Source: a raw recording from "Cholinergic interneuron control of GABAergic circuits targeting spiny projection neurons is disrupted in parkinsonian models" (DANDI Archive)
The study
The authors ask how striatal cholinergic interneurons, which release acetylcholine, influence GABAergic circuits targeting spiny projection neurons, comparing brain slices from control mice and Parkinson's disease models.

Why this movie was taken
It is one of many repeated trials collected to compare electrically evoked acetylcholine release between groups. This is a control (male C57BL/6, mouse 2, slice 2, field 4, trial 3). Striatum in a live 280 µm sagittal slice is imaged by two-photon (920 nm) with GRAB-ACh3.0, a membrane sensor that brightens on binding extracellular acetylcholine. Left: fluorescence, fixed contrast. Right: dF/F against the 3 s before the pulse, -20% (black) to +150% (white). The disc is 50 µm across, 0.13 µm per displayed pixel; black corners and central dot are unscanned. 147 frames cover 0 to 7.501 s, about 51 ms apart. One electrical pulse, from a bipolar electrode outside the field, is logged at 4.95 s. Frames are smoothed in space and over three frames in time, which slightly blurs fast onsets; fine flicker is photon noise. Motion and bleaching are uncorrected. Orientation may be altered, no structures are labelled, and any drug present in this trial is not specified.

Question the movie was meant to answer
Does extracellular acetylcholine signal change around a single electrical pulse in control striatum and, if so, when, where and for how long?

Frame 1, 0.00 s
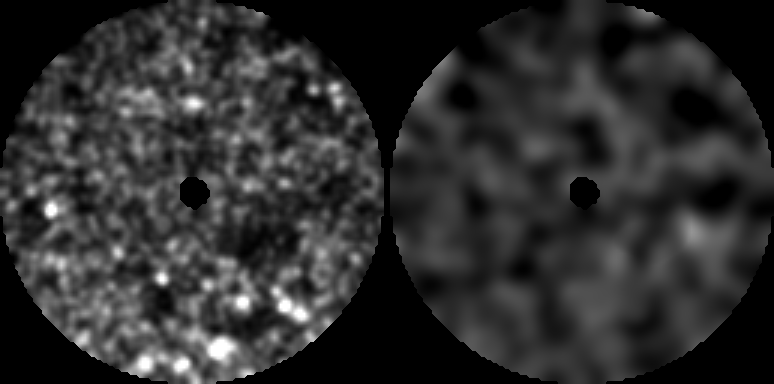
The striatal neuropil is at rest, about five seconds before the stimulus, so any acetylcholine present comes from ongoing release rather than an evoked volley. In striatum generally, cholinergic interneurons are only a small percentage of neurons, yet their dense, varicose axons reach most of the tissue (PMC8878708). Many fire spontaneously, even in slices, and acetylcholinesterase rapidly clears what they release. Acetylcholine acts on muscarinic receptors on spiny projection neurons and terminals, and on nicotinic receptors on dopamine axons and some GABAergic interneurons, which is how it can shape inhibition of the projection neurons (PMC9142149).

GRAB-ACh3.0 sits in cell membranes, and the fine mottled fluorescence fits many thin processes packed together. A dimmer patch beside the centre, roughly 10 µm wide, may be an unlabelled cell body, while the compact bright spots could be sensor-rich membrane or autofluorescent material; neither is identified here. dF/F is patchy, and its small islands are as likely photon noise as local release. The field as a whole nevertheless sits about 10% above the later pre-pulse baseline. Higher tonic acetylcholine could do this, but so could fluorophores that have not yet bleached, and one frame cannot separate them. The pulse will test whether nearby cholinergic axons can be driven to release together.

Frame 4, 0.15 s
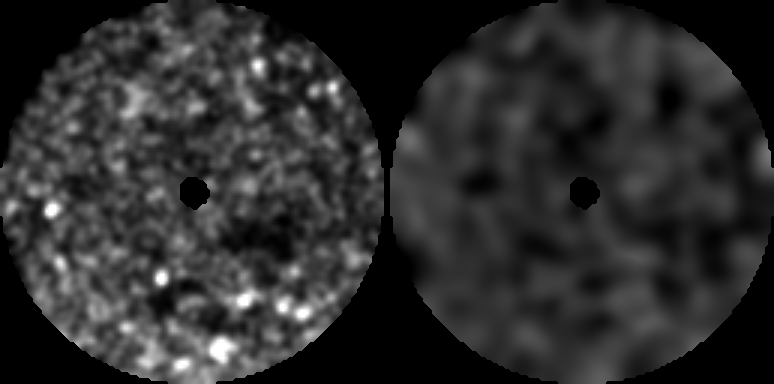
The striatal neuropil stays at rest: no new rise in extracellular acetylcholine spreads across the field during these 150 ms. Its average dF/F holds about 10% above the later pre-pulse baseline and eases by only about 1%. The brightest dF/F patch at the start, to one side of the centre, has mostly faded by the next frame, and a faint ring between the centre and the field's edge dissolves just as quickly.

Sensor kinetics argue against reading these islands as release. In other work, GRAB-ACh3.0 takes hundreds of milliseconds to dim after acetylcholine is removed, so a real local transient should fade over several frames even if acetylcholinesterase cleared the transmitter within milliseconds. Islands that vanish within 50 to 100 ms are therefore probably photon noise. The raised level shared by the whole field is different, since averaging removes most of that noise; early bleaching or higher tonic acetylcholine could each cause it.

The dim, possibly somatic patch and most compact bright spots hold their places, so they are lasting tissue features rather than release events.

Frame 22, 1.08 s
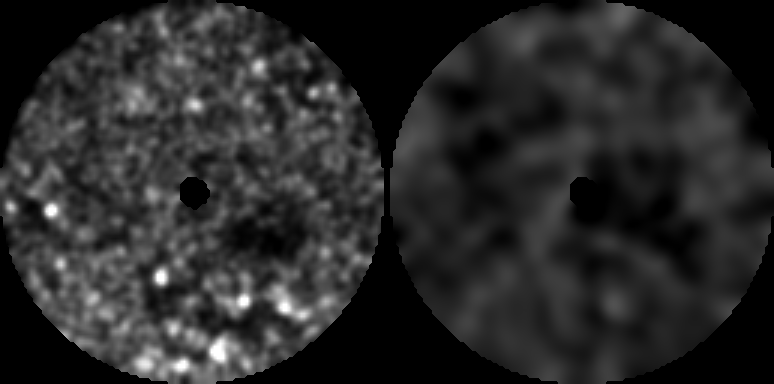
The striatal neuropil remains at rest, with no local rise in extracellular acetylcholine that persists or spreads. Its average fluorescence, however, slides from about 10% to 5% above the later baseline. The fall occurs in all parts of the field and includes compact bright spots. This fits early bleaching better than a drop in tonic acetylcholine, although the movie does not isolate the two. A partial recovery of 2-3% around 0.62-0.77 s is close to the noise and lies mostly in one half of the tissue. Patches of dF/F appear in different places every 150 ms or so and do not grow or return to a fixed site, as repeated release from one axonal varicosity might. They still look like photon noise.

This quiet does not mean the cholinergic axons are silent. In other slice work, cholinergic interneurons fire irregularly at about 3-10 spikes per second (PMC8878708), so active ones could have fired several times in this interval. If their spikes are unsynchronised, the small releases would probably blend into a steady background or stay below this noise. What the movie does argue against is a large, spontaneous synchronous release here so far.

The dim, possibly somatic patch and the main bright spots stay put, so tissue drift is unlikely to be hiding a response.

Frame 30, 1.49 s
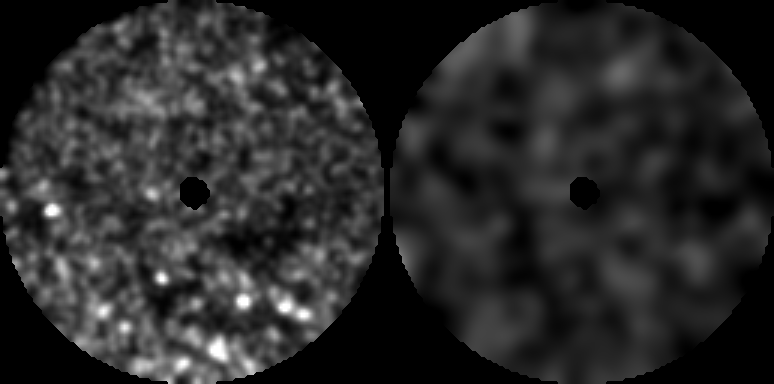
The striatal neuropil stays at rest, with no sign of coordinated acetylcholine release. The one feature worth testing is a low-dF/F zone beside the centre at 1.08 s, which shrinks and largely fills in by about 1.28 s. It is unlikely to be a pause in cholinergic firing, because cholinergic axons overlap so densely in striatum that a shared pause should lower the signal more widely. The zone partly overlaps the dim, possibly somatic patch, where few photons make dF/F especially unreliable, so noise is the simpler reading.

This interval also precedes the 3 s baseline window, so nothing in the calculation forces its dF/F to average zero. The whole field wavers between about 2% and 5% above that baseline, well below its level at the start of the recording. The early decline has therefore slowed. Bleaching that is fastest when scanning begins would look like this, and the decline means a slow fall in tonic acetylcholine cannot be ruled out from the sensor alone.

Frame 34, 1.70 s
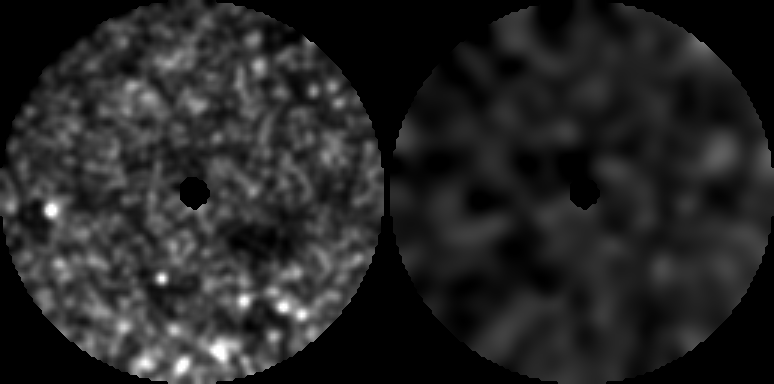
The striatal neuropil stays at rest, and no local acetylcholine signal builds or spreads. The whole field drops from nearly 5% above the later baseline to about baseline. The drop is uneven, larger in one half of the tissue, and probably combines the slow early decline with chance fluctuation; a fall this patchy is weak evidence for a shared pause in cholinergic firing. The best candidate for spontaneous release is a patch at the field's edge. It stays modestly raised from 1.49 to about 1.59 s, then fades by 1.70 s.

A release site just outside the field could in principle brighten an edge this way. However, the patch is lost within about 100 ms, faster than GRAB-ACh3.0 usually dims after acetylcholine is removed. The tissue there is also dim, and averaging over three frames can stretch one chance fluctuation to about this length, so photon noise remains more likely.

The dim, possibly somatic patch and the main bright spots stay put, so drift is not a likely cause.

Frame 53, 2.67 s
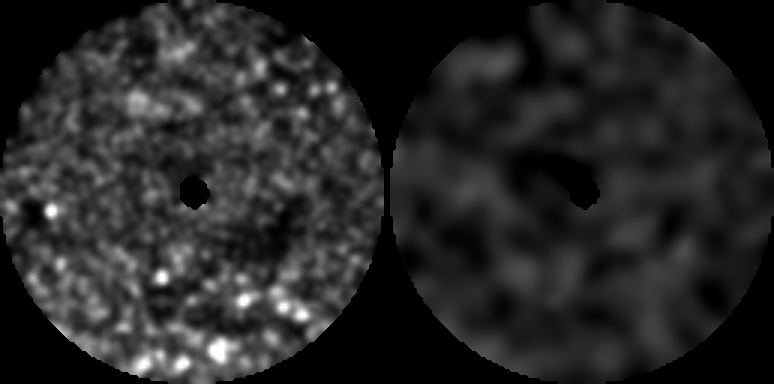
The striatal neuropil is still at rest, with no shared rise or fall in extracellular acetylcholine. The best local candidate is a faintly raised area about 10 µm across, to one side of the centre at 2.36 s. By 2.52 s it has broken up and a curved patch nearer the centre stands out instead, but that too has largely gone by 2.67 s. Acetylcholine spreading from one site should leave an overlapping, fading GRAB-ACh3.0 signal, so this reshuffling is probably photon noise. Release from single varicosities could still be too small or brief to detect here.

From about 1.95 s these frames fall within the 3 s baseline, so an average near zero is now partly built in and says little about tonic acetylcholine. The useful evidence is the lack of a sustained departure, which leaves a fairly steady reference for the pulse. The main bright spots stay in place, arguing against large drift.

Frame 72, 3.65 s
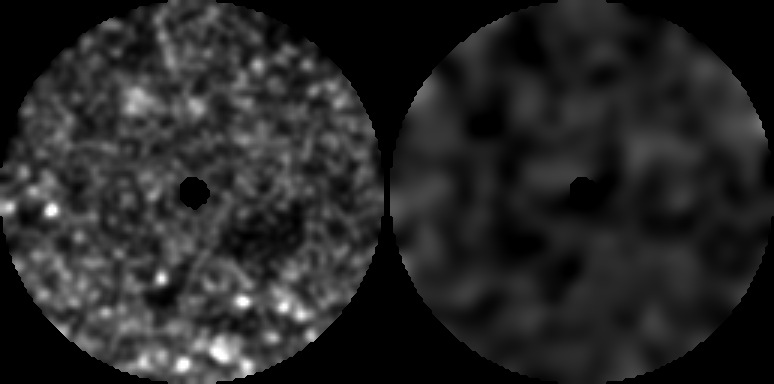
The striatal neuropil remains at rest, with no shared rise in extracellular acetylcholine about 1.3 s before the pulse. One local candidate is better than most: a small patch beside the centre is modestly raised at both 3.19 and 3.34 s, in nearly the same place, and is gone by 3.49 s. Those two moments are far enough apart that three-frame averaging alone should not link them, so brief release from nearby cholinergic varicosities is possible.

However, the patch lies over the dim, possibly somatic area, where a few extra photons make a large fractional change. It neither spreads nor recurs by 3.65 s, so chance remains the likelier reading.

That dim area looks darker and better defined again at 3.65 s, and faint thin lines, perhaps neuronal processes, appear beside it and near the field's edge. Slight focus movement or noise could explain both; the main bright spots barely move, so sideways drift is small.

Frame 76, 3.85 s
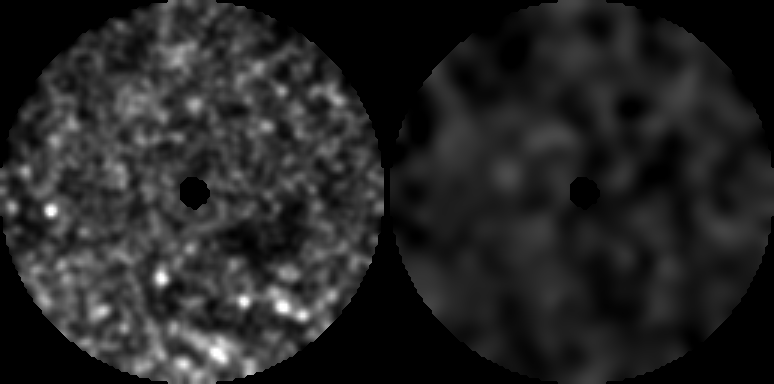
The striatal neuropil remains at rest about 1.1 s before the pulse, with no shared rise in extracellular acetylcholine. The best local candidate is a patch about 4-5 µm across, between the centre and the field's edge. It is hinted at by 3.75 s, clearest at 3.80 s and still present, but smaller, at 3.85 s. A few cholinergic varicosities releasing together could produce a spot this size, but spreading transmitter should broaden the GRAB-ACh3.0 signal rather than narrow it. Three-frame averaging can also link a chance fluctuation across this span, so noise remains likelier. A second patch farther out has already lost its peak.

The thin lines noted at 3.65 s have largely faded, while another faint line appears elsewhere near the edge. This weakens their reading as neuronal processes, which should persist if focus is stable. The dim, possibly somatic area and the main bright spots remain in place, so sideways drift is still small.

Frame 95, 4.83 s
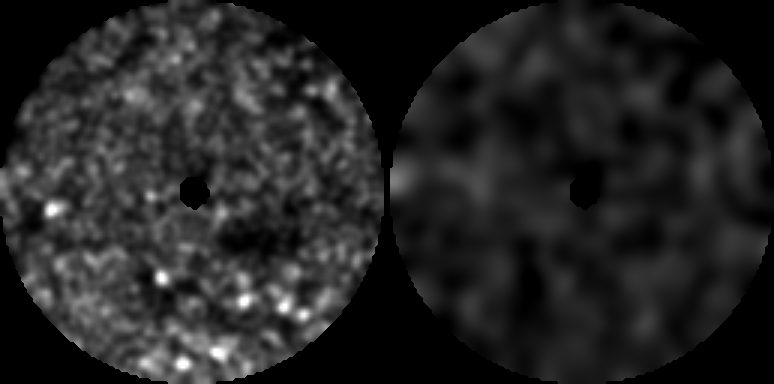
The striatal neuropil is still at rest about 0.12 s before the pulse, with no shared rise or fall in extracellular acetylcholine. The small patch noted at 3.85 s has gone by 4.01 s, which further weakens its reading as release. The brightest spot now is at the field's edge, and a fainter rise occupied nearly the same place at 4.16 s but not at 4.52 or 4.68 s. Recurrence could mean a repeatedly active cholinergic varicosity, but the edge is dim and poorly sampled, so noise remains likelier.

The dim, possibly somatic patch and main bright spots hold position, leaving a stable reference. This frame is early enough that three-frame averaging should not mix in the evoked response. If the pulse recruits many cholinergic axons together, acetylcholine should rise over overlapping territories, and GRAB-ACh3.0 should brighten broadly and stay bright for several frames, unlike these scattered islands.

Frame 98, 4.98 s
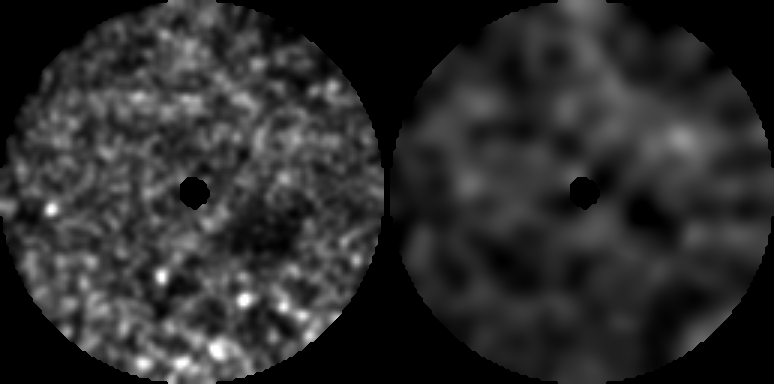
The striatal neuropil responds to the pulse: about 30 ms after it, GRAB-ACh3.0 is brighter over most of the field, by about 10% on average compared with 4.83 s. At 4.88 s the average had not changed and the tissue still showed only scattered islands. The rise is about 4% at 4.93 s and much larger by 4.98 s, well beyond any rise of this speed in the preceding three seconds. It is uneven: one half of the neuropil gains about 15% and the opposite half about 6%, with a brighter spot between the centre and the edge.

The pulse probably fires cholinergic axons directly, opening presynaptic calcium channels and releasing acetylcholine within milliseconds. Because the axons of different cholinergic interneurons overlap, near-synchronous release should lift the signal over a wide area, as here. The unevenness may reflect which axons were recruited or how much sensor each area carries. Three-frame averaging mixes later signal into both 4.93 and 4.98 s, so the apparent pre-pulse rise does not show that release came first.

The bright spot alone could be noise, but the field-wide step is not easily explained that way. The main bright spots have not moved, so a lateral shift is not the cause.

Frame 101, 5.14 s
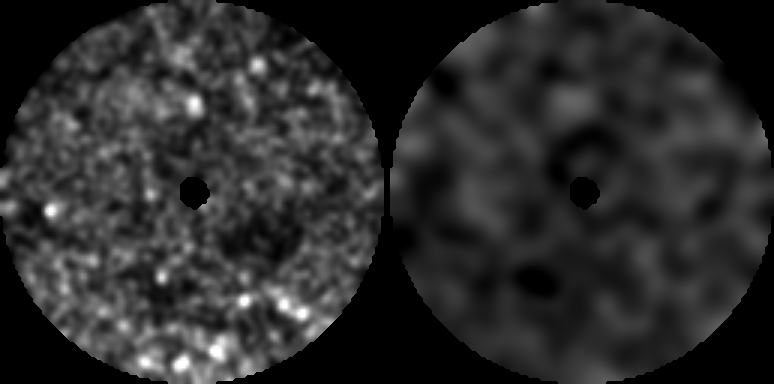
The striatal neuropil now passes through the peak of a weak but broad acetylcholine response. Averaged over the field, GRAB-ACh3.0 is highest at 5.03 s, about 11% above its pre-pulse level, and is still about 9% above it at 5.14 s, roughly 190 ms after the pulse. The change is hard to see because local photon noise is larger than the response, so the frame looks like scattered islands even while most areas are raised. The brightest spot seen at 4.98 s stays in place as it fades.

The fast rise and slower decline fit a single synchronous release. In other work acetylcholinesterase clears the transmitter quickly, and GRAB-ACh3.0 then dims over hundreds of milliseconds, so this decline is partly the sensor's own. The small amplitude could mean few recruited axons, low sensor expression, background fluorescence that does not respond, or partial block by an unspecified drug. Complete block of release or of the sensor is ruled out if the rise is acetylcholine.

Two compact spots are brighter by 5.14 s while another dims. All are lasting features, so slight focus change may contribute, and they are weak evidence for local release.

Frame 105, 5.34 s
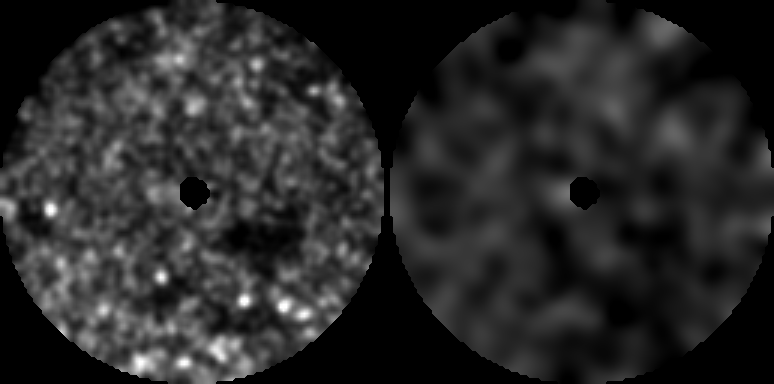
The striatal neuropil is recovering from the evoked acetylcholine release. Field-averaged GRAB-ACh3.0 declines steadily from 5.19 s and at 5.34 s, about 390 ms after the pulse, is still about 5% above its pre-pulse level, roughly half the peak. Diffusion and acetylcholinesterase probably removed most of the transmitter sooner, with the sensor's slow unbinding stretching the signal. Any receptors on GABAergic interneurons or dopamine axons may therefore have seen a shorter pulse of acetylcholine than this trace suggests.

The decline is broad, although dF/F in any one place remains patchy. Two neighbouring patches a few micrometres wide, between the centre and the edge, stand out at 5.24-5.34 s. The outer one lies where the brightest spot appeared at 4.98 s, so it may be a more responsive area that stayed raised rather than a late release site. Its second brightening is close to the noise.

Synchronous stimulation can also make cholinergic interneurons pause, as known from other slices, but no shared dip below baseline appears here. Tonic acetylcholine may be too low, or the remaining evoked signal too large, to reveal one.

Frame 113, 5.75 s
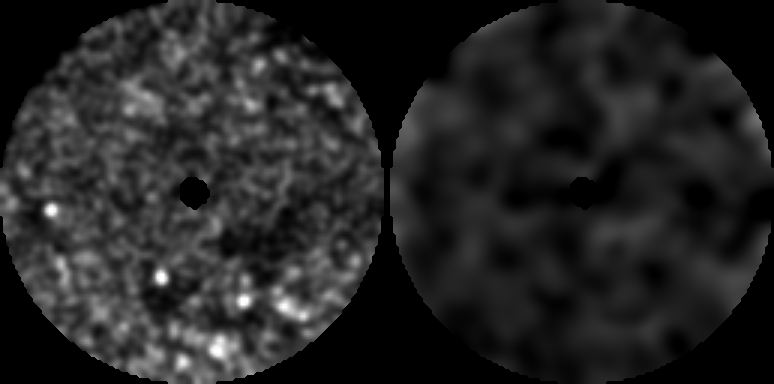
The striatal neuropil returns to its pre-pulse state as the evoked acetylcholine signal ends. Field-averaged GRAB-ACh3.0 is about 3% above its pre-pulse level at 5.39-5.55 s and indistinguishable from it by 5.60-5.75 s, some 650-800 ms after the pulse. The fall is close to exponential with a time constant of about 0.4 s, which sensor unbinding as well as transmitter clearance would set. One pulse therefore produces one transient, and nothing here suggests continued release afterwards.

The signal does not drop clearly below baseline, so a pause in cholinergic firing that lowers tonic acetylcholine is not demonstrated. A small dip could be hidden by the tail of the response or by slow bleaching.

Of the two patches noted at 5.34 s, the outer one is still raised at 5.39 s, weak at 5.50 s, raised again at 5.60 s and near baseline by 5.75 s. It overlaps the site that was brightest just after the pulse, so it may be the slow tail of a more responsive area. Its ups and downs are within the local noise.

The dim, possibly somatic patch has become less distinct, while the main bright spots have not moved.

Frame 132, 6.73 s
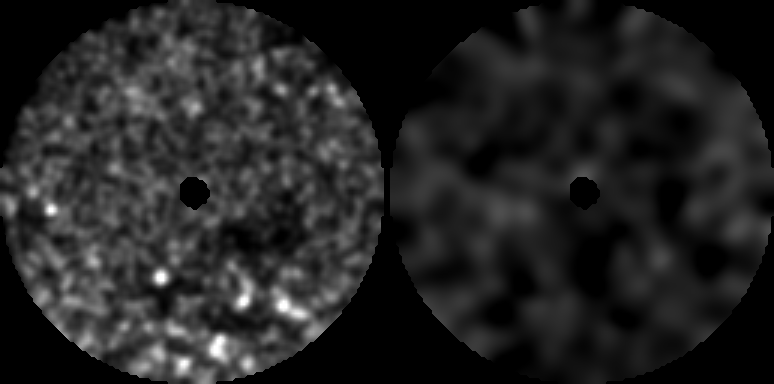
The striatal neuropil stays at rest from 0.8 to 1.8 s after the pulse: the evoked acetylcholine signal does not return, and no second shared rise follows. In other slices, cholinergic interneurons can fire a rebound after a pause, but no synchronous increase appears here, although a weak one could stay below the noise.

Field-averaged dF/F drifts to about 1-2% below the level just before the pulse. The slow decline seen throughout the baseline, about 1% per second, accounts for most of this, so it is better explained by bleaching than by a lasting fall in tonic acetylcholine. A deeper low at 6.06 s is largely gone by 6.17 s. Such a brief dip is faster than GRAB-ACh3.0 would be expected to follow and is probably noise.

The best local candidate is a patch between the centre and the edge at 5.75 s, which widens into a band by 5.91 s and breaks up by 6.06 s. It comes too late for directly driven axons and fades quickly for GRAB-ACh3.0, so noise is likelier.

The dim, possibly somatic patch varies in clarity but persists, so its fading at 5.75 s was not a lasting change.

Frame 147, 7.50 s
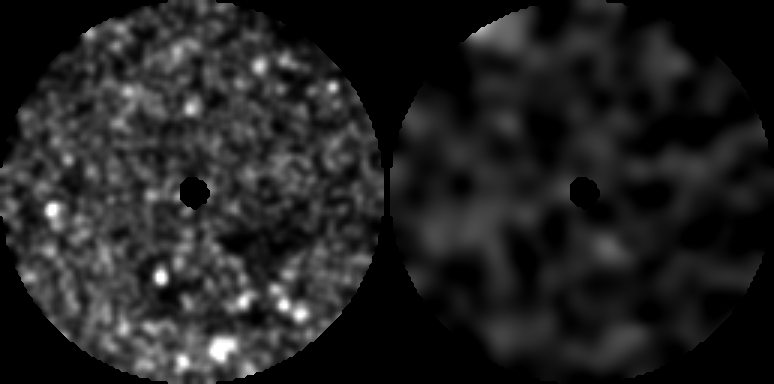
The striatal neuropil ends the recording at rest, with no lasting change in extracellular acetylcholine out to 2.55 s after the pulse. Field-averaged dF/F finishes about 3% below the baseline mean, close to what the slow decline before the pulse predicts, so bleaching explains it without a loss of tonic acetylcholine. The strongest local rise, at the field's edge at 7.50 s, is absent there at 7.40 s. It is probably noise, because the edge is dim and the last frame has fewer neighbours to average with, which may also explain its coarser patches.

A thin dark line near the edge recurs at 6.88 and 7.09 s, so it may be an unlabelled process. The dim, possibly somatic patch and main bright spots persist, making lost tissue or large drift unlikely.

For this trial, then, the pulse evokes a small, single acetylcholine transient. It is present by 4.98 s, peaks near 5.03 s at about 11% above the pre-pulse level, falls by half in about 0.3 s and is over by roughly 5.6-5.75 s. It covers most of the field unevenly. Few recruited axons, an unspecified drug, low sensor expression or unresponsive background fluorescence could each explain its small size.

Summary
Striatal cholinergic interneurons spread dense, varicose axons through the neuropil (PMC8878708). In other work, their acetylcholine acts on muscarinic and nicotinic receptors, including nicotinic receptors on some GABAergic interneurons that inhibit projection neurons (PMC9142149), before acetylcholinesterase clears it. A single pulse can fire many such axons together, so GRAB-ACh3.0 should brighten widely and stay bright for several frames.

Here the neuropil does this weakly. Before the pulse it is at rest: scattered dF/F islands move or vanish too quickly to be convincing release. The field average falls from about 10% above baseline at the start to near baseline by 1.7-2 s, then declines about 1% per second. Compact spots that barely respond to the pulse dim early too, so bleaching is the likelier cause. After the 4.95 s pulse, the sensor rises across most of the field by 4.98 s, peaks near 5.03 s at about 11% above its pre-pulse level, is still about 5% above it at 5.34 s, and returns by about 5.6-5.75 s. No second rise and no clear pause-like fall follows by 7.50 s. Lateral drift is negligible.

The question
Yes, for this trial: extracellular acetylcholine signal rises after the single pulse. The onset coincides with the pulse within the 51 ms frame time and three-frame averaging. The rise covers most of the field but is uneven: over 4.98-5.19 s one half gains about 14% and the opposite half about 6%. It falls by half in about 0.3 s and ends within roughly 0.65-0.8 s. Comparable windows later in the pre-pulse period never changed by more than about 2%. Local photon noise exceeds the response, so it is obvious only when the field is averaged and no single release site can be assigned. The decay includes sensor unbinding, so free acetylcholine was probably briefer. The time course resembles that in other control recordings, but the size does not: another field in this slice peaked near 19%, and two other control mice near 68% and 93%. One trial cannot represent control striatum. The movie does not show which axons released, or rule out a drug effect on amplitude.

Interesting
1. The response is small but has the usual shape. Few recruited axons, distance from the electrode, low sensor expression, unresponsive background fluorescence or a drug could each shrink it. Confidence is high that the rise is real, low on why it is small. Varying stimulus intensity, applying acetylcholine to measure the sensor's full range, and tetrodotoxin or a muscarinic antagonist that blocks the sensor would separate these.

2. Several compact bright spots last throughout, two beside small dark pockets. As a group, the brightest pixels rise by only about 3% after the pulse while typical neuropil rises by about 11%, although display clipping hides part of any rise. They could be lipofuscin or internalised sensor. Confidence is moderate that they are mostly not responsive surface sensor. Spectral imaging and sensor-free slices would test this.

3. A patch between the centre and the edge is brightest at 4.98-5.03 s and raised again at 5.29-5.39 s. It may be a more responsive area, with more release or more sensor. Confidence is low, since its later brightening is close to local noise. Repeated trials aligned at the same field would show whether it recurs.

4. A dim area about 11 µm wide persists beside the centre. It may be an unlabelled cell body, perhaps a spiny projection neuron. Confidence is moderate for a lasting structure, low for cell type. A z-stack with a cell fill would test it.

